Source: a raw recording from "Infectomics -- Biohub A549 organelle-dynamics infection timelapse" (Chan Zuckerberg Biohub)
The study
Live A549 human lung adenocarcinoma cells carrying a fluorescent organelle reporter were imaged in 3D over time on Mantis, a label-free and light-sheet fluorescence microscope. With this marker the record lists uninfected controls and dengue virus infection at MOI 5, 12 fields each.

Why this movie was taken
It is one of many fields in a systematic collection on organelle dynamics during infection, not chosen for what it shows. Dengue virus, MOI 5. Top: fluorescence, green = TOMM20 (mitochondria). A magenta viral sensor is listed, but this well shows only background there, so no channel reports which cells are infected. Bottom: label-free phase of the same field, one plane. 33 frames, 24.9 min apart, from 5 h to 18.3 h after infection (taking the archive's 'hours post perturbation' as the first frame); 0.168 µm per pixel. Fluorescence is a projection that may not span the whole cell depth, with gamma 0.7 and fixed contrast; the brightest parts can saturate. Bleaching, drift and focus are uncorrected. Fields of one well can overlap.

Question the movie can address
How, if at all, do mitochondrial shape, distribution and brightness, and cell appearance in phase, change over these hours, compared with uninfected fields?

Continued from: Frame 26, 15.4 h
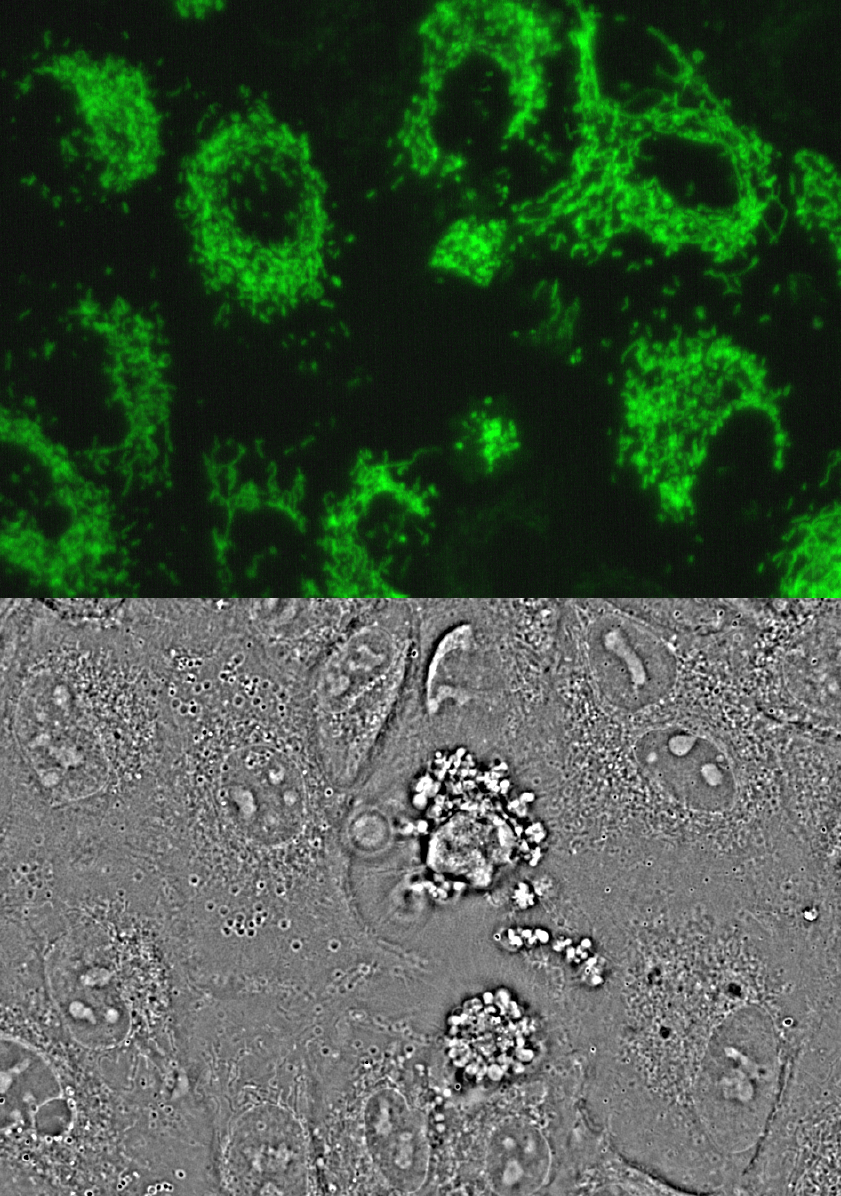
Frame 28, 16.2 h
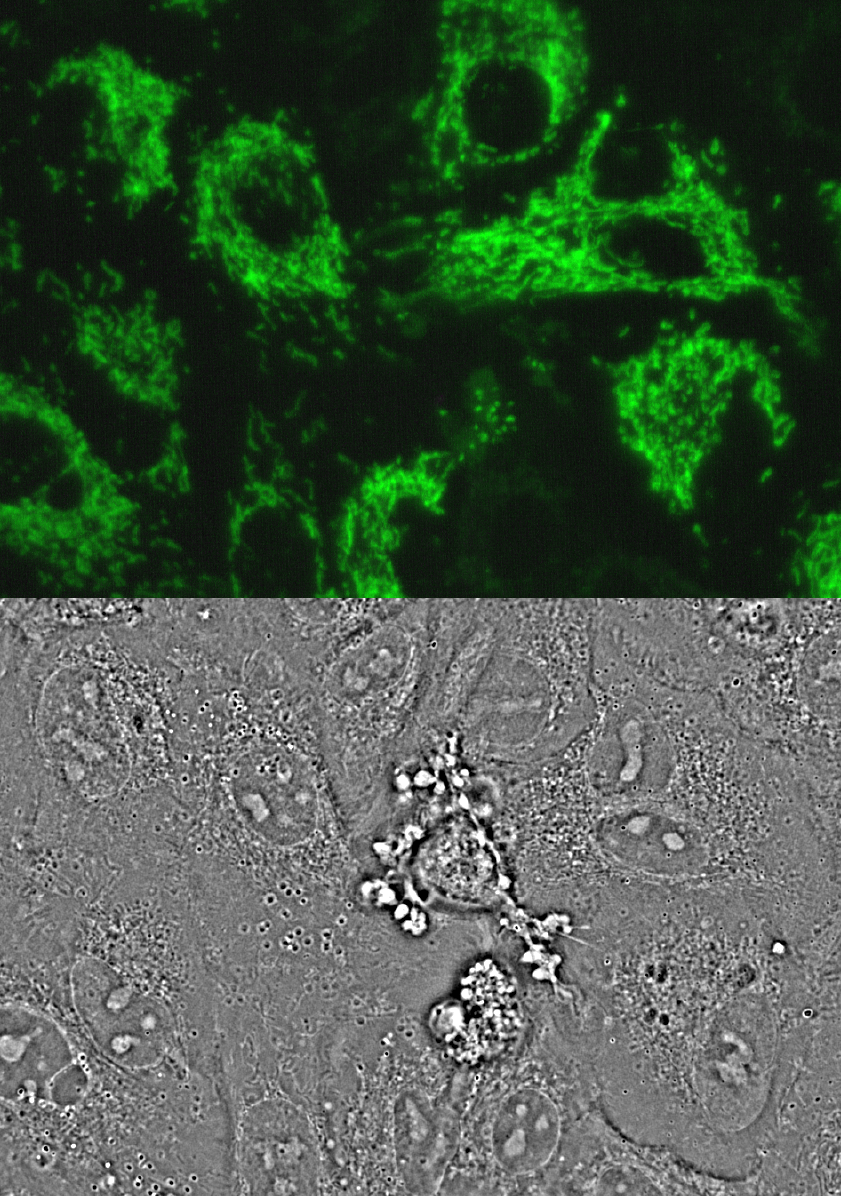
The two dying cells are breaking down while their neighbour closes over the space they left. The lower corpse's mitochondrial clump scatters into separate puncta within a faint haze, consistent with fragmentation and perhaps reporter leaving the membrane, and it swells one large smooth bleb by 15.8 h. The upper corpse gathers its mitochondria into a bright rounded mass at 15.8 h, while its blebs cluster on thin, branching strands, probably retraction fibres or apoptotic protrusions.

By 16.2 h the upper-right cell's mitochondrial lobe occupies the corpse's position, so the mass can no longer be distinguished. That cell probably crawls beneath the body, as epithelial neighbours do during extrusion: its mitochondria align along a straight margin and the lower nucleus stretches the same way. Its mesh surrounds two nuclei that have stayed side by side for hours, so it is probably binucleate, though two overlapping cells remain possible.

The upper right-of-centre cell's arch closes into a ring as its bright phase crescent flattens. No other cell inside the field collapses, but a compact, refractile body without TOMM20 signal, probably the remains of a cell that died just outside view, appears at the upper edge by 16.2 h.

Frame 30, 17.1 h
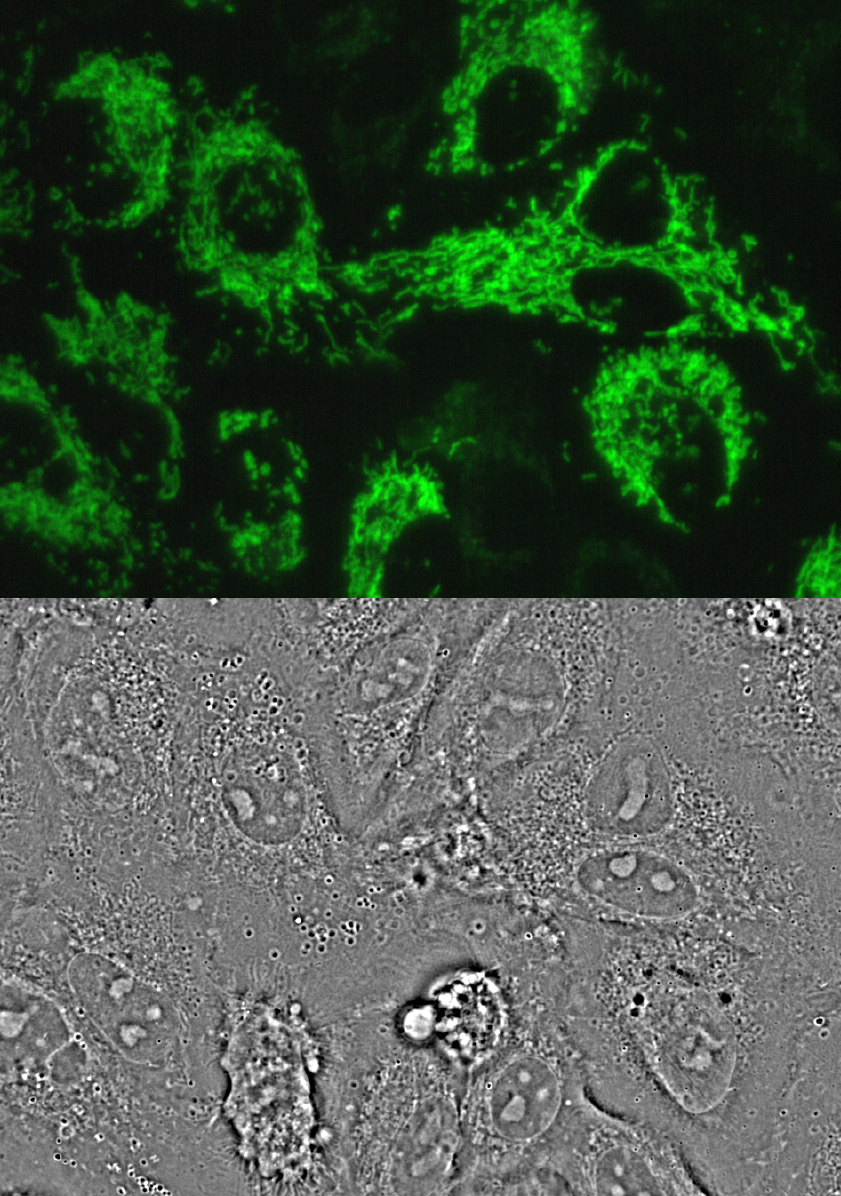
A third cell, left of lower centre, has abruptly pulled in and is probably starting to die. At 16.6 h it is still flat, with threadlike mitochondria around its nucleus; by 17.1 h it is a narrow, rough body with small blebs and a fringe of fine processes, probably retraction fibres. Its mitochondria have become sparse, thick clumps around a dark centre. Mitotic rounding remains possible, but the dividing cell at 11.7 h looked smoother. A third death would fit spreading dengue damage, without showing that this cell is infected.

The upper corpse's blebs disappear by 16.6 h, leaving granular residue, so the body probably detached or was lifted out of the phase plane. The upper-right cell's aligned mitochondrial tubules now reach past this site, supporting closure beneath it. The lower corpse loses nearly all its puncta, keeping a faint haze, and compacts beside its smooth bleb.

In the right-hand cell, the nucleus moves inward as its mitochondrial patch opens into a crescent, so repositioning continues. Several dark, round bodies sit among its mitochondria; they may be vacuoles or lysosomes, and whether they mean stress is unknown.

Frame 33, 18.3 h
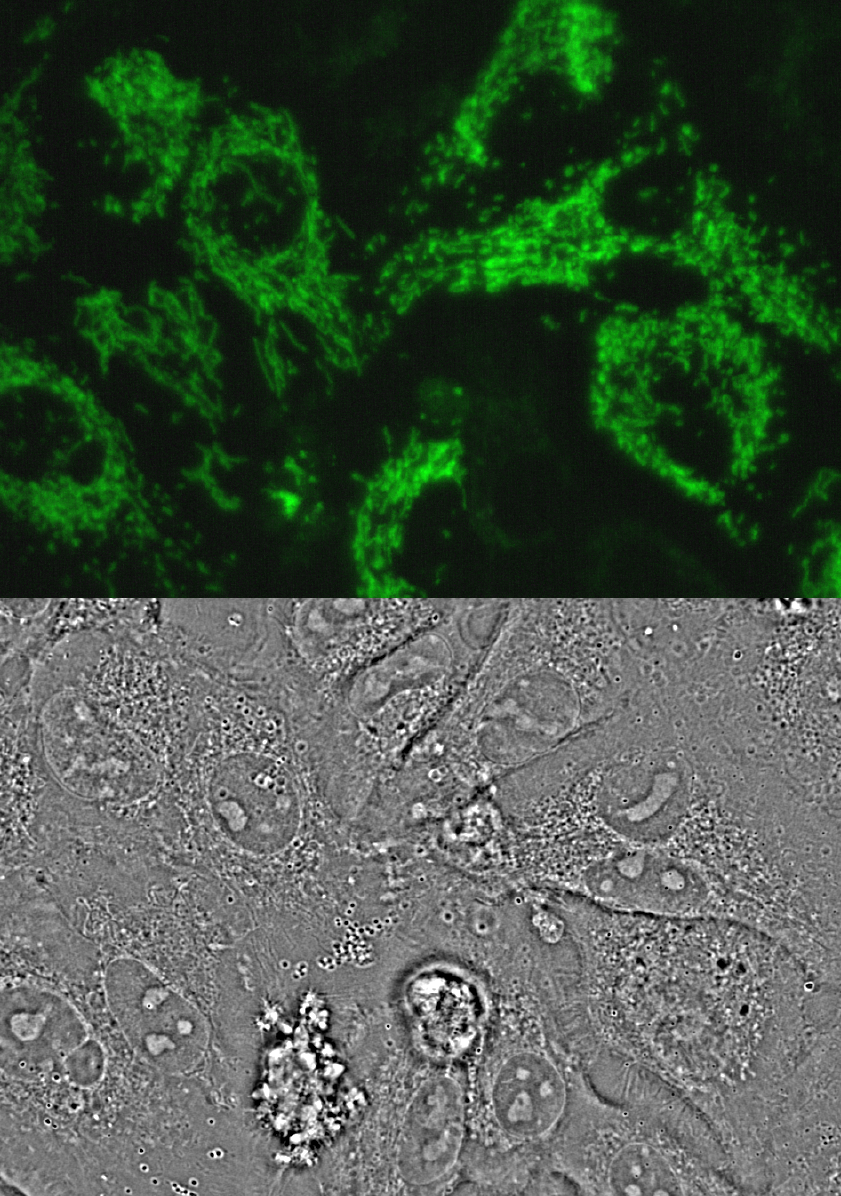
The third cell is now clearly dying, which excludes the mitotic rounding I left open. It retracts further by 17.5 h, becomes a compact blebbing body by 17.9 h and breaks into a cluster of bright blebs by 18.3 h, while its TOMM20 signal shrinks to a small clump. This sequence looks apoptotic. The lower corpse rounds up with faint diffuse signal and one or two remaining puncta, so reporter may be leaving its mitochondria. The upper corpse's granular remains persist, making complete detachment less likely than I suggested.

In the paired-nucleus cell, long tubules give way to shorter rods by 17.5 h, mainly on the side away from the corpse. Fission is plausible, since cells to the left still hold long threads at 18.3 h.

The right-hand cell's crescent nearly closes into a ring as coarse texture hides its nucleus at 18.3 h; pre-mitotic thickening or early injury could explain this.

Three deaths occur late, but surviving mitochondria show no shared collapse. Uninfected fields over the same hours show divisions but no blebbing death, so the deaths fit dengue infection, although one control well and unmarked infected cells cannot prove it.

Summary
In these dengue-exposed A549 cells, TOMM20 maps mitochondria that are probably arranged by microtubule transport, nuclear movement, and fusion and fission. At 5.0 h short rods and tubules surround or cap nuclei. Until about 14 h cells convert rings, arches and crescents into one another, each on its own schedule; one crescent lasts for hours before becoming a ring by 14.1 h. A lower central cell rounds at 11.7 h, separates into daughters by 12.1 h, and its mitochondria regather by 12.5 h; another probable division occurs at the upper edge around 14 h. The former crescent cell and the upper daughter retract and bleb by 15.0 h, an apoptosis-like death. A third cell retracts by 17.1 h and is breaking into blebs by 18.3 h, and a refractile body, probably remains from outside view, appears at the upper edge by 16.2 h. The dying cells' mitochondria collapse into clumps, while the paired-nucleus neighbour extends over the vacated site by 16.2 h. At 18.3 h survivors hold mitochondria of differing lengths.

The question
The movie answers the question partly. Distribution changes continually but without a shared direction (5.0, 9.6, 12.5 h), and control cells also hold rings, caps and crescents. Shape diverges late: cells to the left carry long threads, while the right-hand and paired-nucleus cells hold mainly shorter rods (18.3 h). Across the field, however, apparent mitochondrial length follows focus; at matched sharpness it is about 1.7 µm both early and late. Control fields end slightly shorter, but so does one of the two other fields of this dengue well, so no consistent infection effect on length appears. Labelled areas dim by about a fifth over the movie, against no more than a tenth in three controls; another field of the infected well dims by only 6%, and of three survivors followed to 15.0 h two dimmed while one did not, so this is not a clear effect of infection.

The clearest difference is death. Three cells die here after 14.6 h, and two other fields of this well also show blebbing deaths, whereas three uninfected fields show divisions but no blebbing death in their readable frames. Dengue is therefore a reasonable cause. It is not proven, because these fields come from one well each, may overlap, and carry no mark of infection.

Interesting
First, the upper central cell has longer mitochondria at 17.5–18.3 h (about 1.9–2.0 µm, against 1.5–1.7 µm at 15.4–16.2 h). Lipophagy feeding mitochondria, as described in dengue infection (PMC3185800), would predict loss of its refractile bodies if these are lipid droplets. Instead most remain, and a group now lies beyond its lower side, so redistribution fits better. Confidence is moderate for the lengthening, because focus varies and only one cell shows it. BODIPY imaging with viral staining would test the link.

Second, the first two deaths are adjacent and nearly simultaneous, one about three hours after division. Shared infection, local signalling, mitotic damage or chance could explain this. The deaths and the lineage are clear, but not the cause. A live caspase reporter, viral staining and spatial statistics against controls would help.

Third, the lower-left nucleus has a small round compartment beside it from 5.0 to 18.3 h, possibly a micronucleus or lobe. Its presence in the first frame shows that it did not arise during the movie. Micronuclei can activate cGAS–STING, and dengue protease cleaves STING (PMC7354927). Its presence is clear, its identity uncertain; DNA, lamin and cGAS staining would decide.

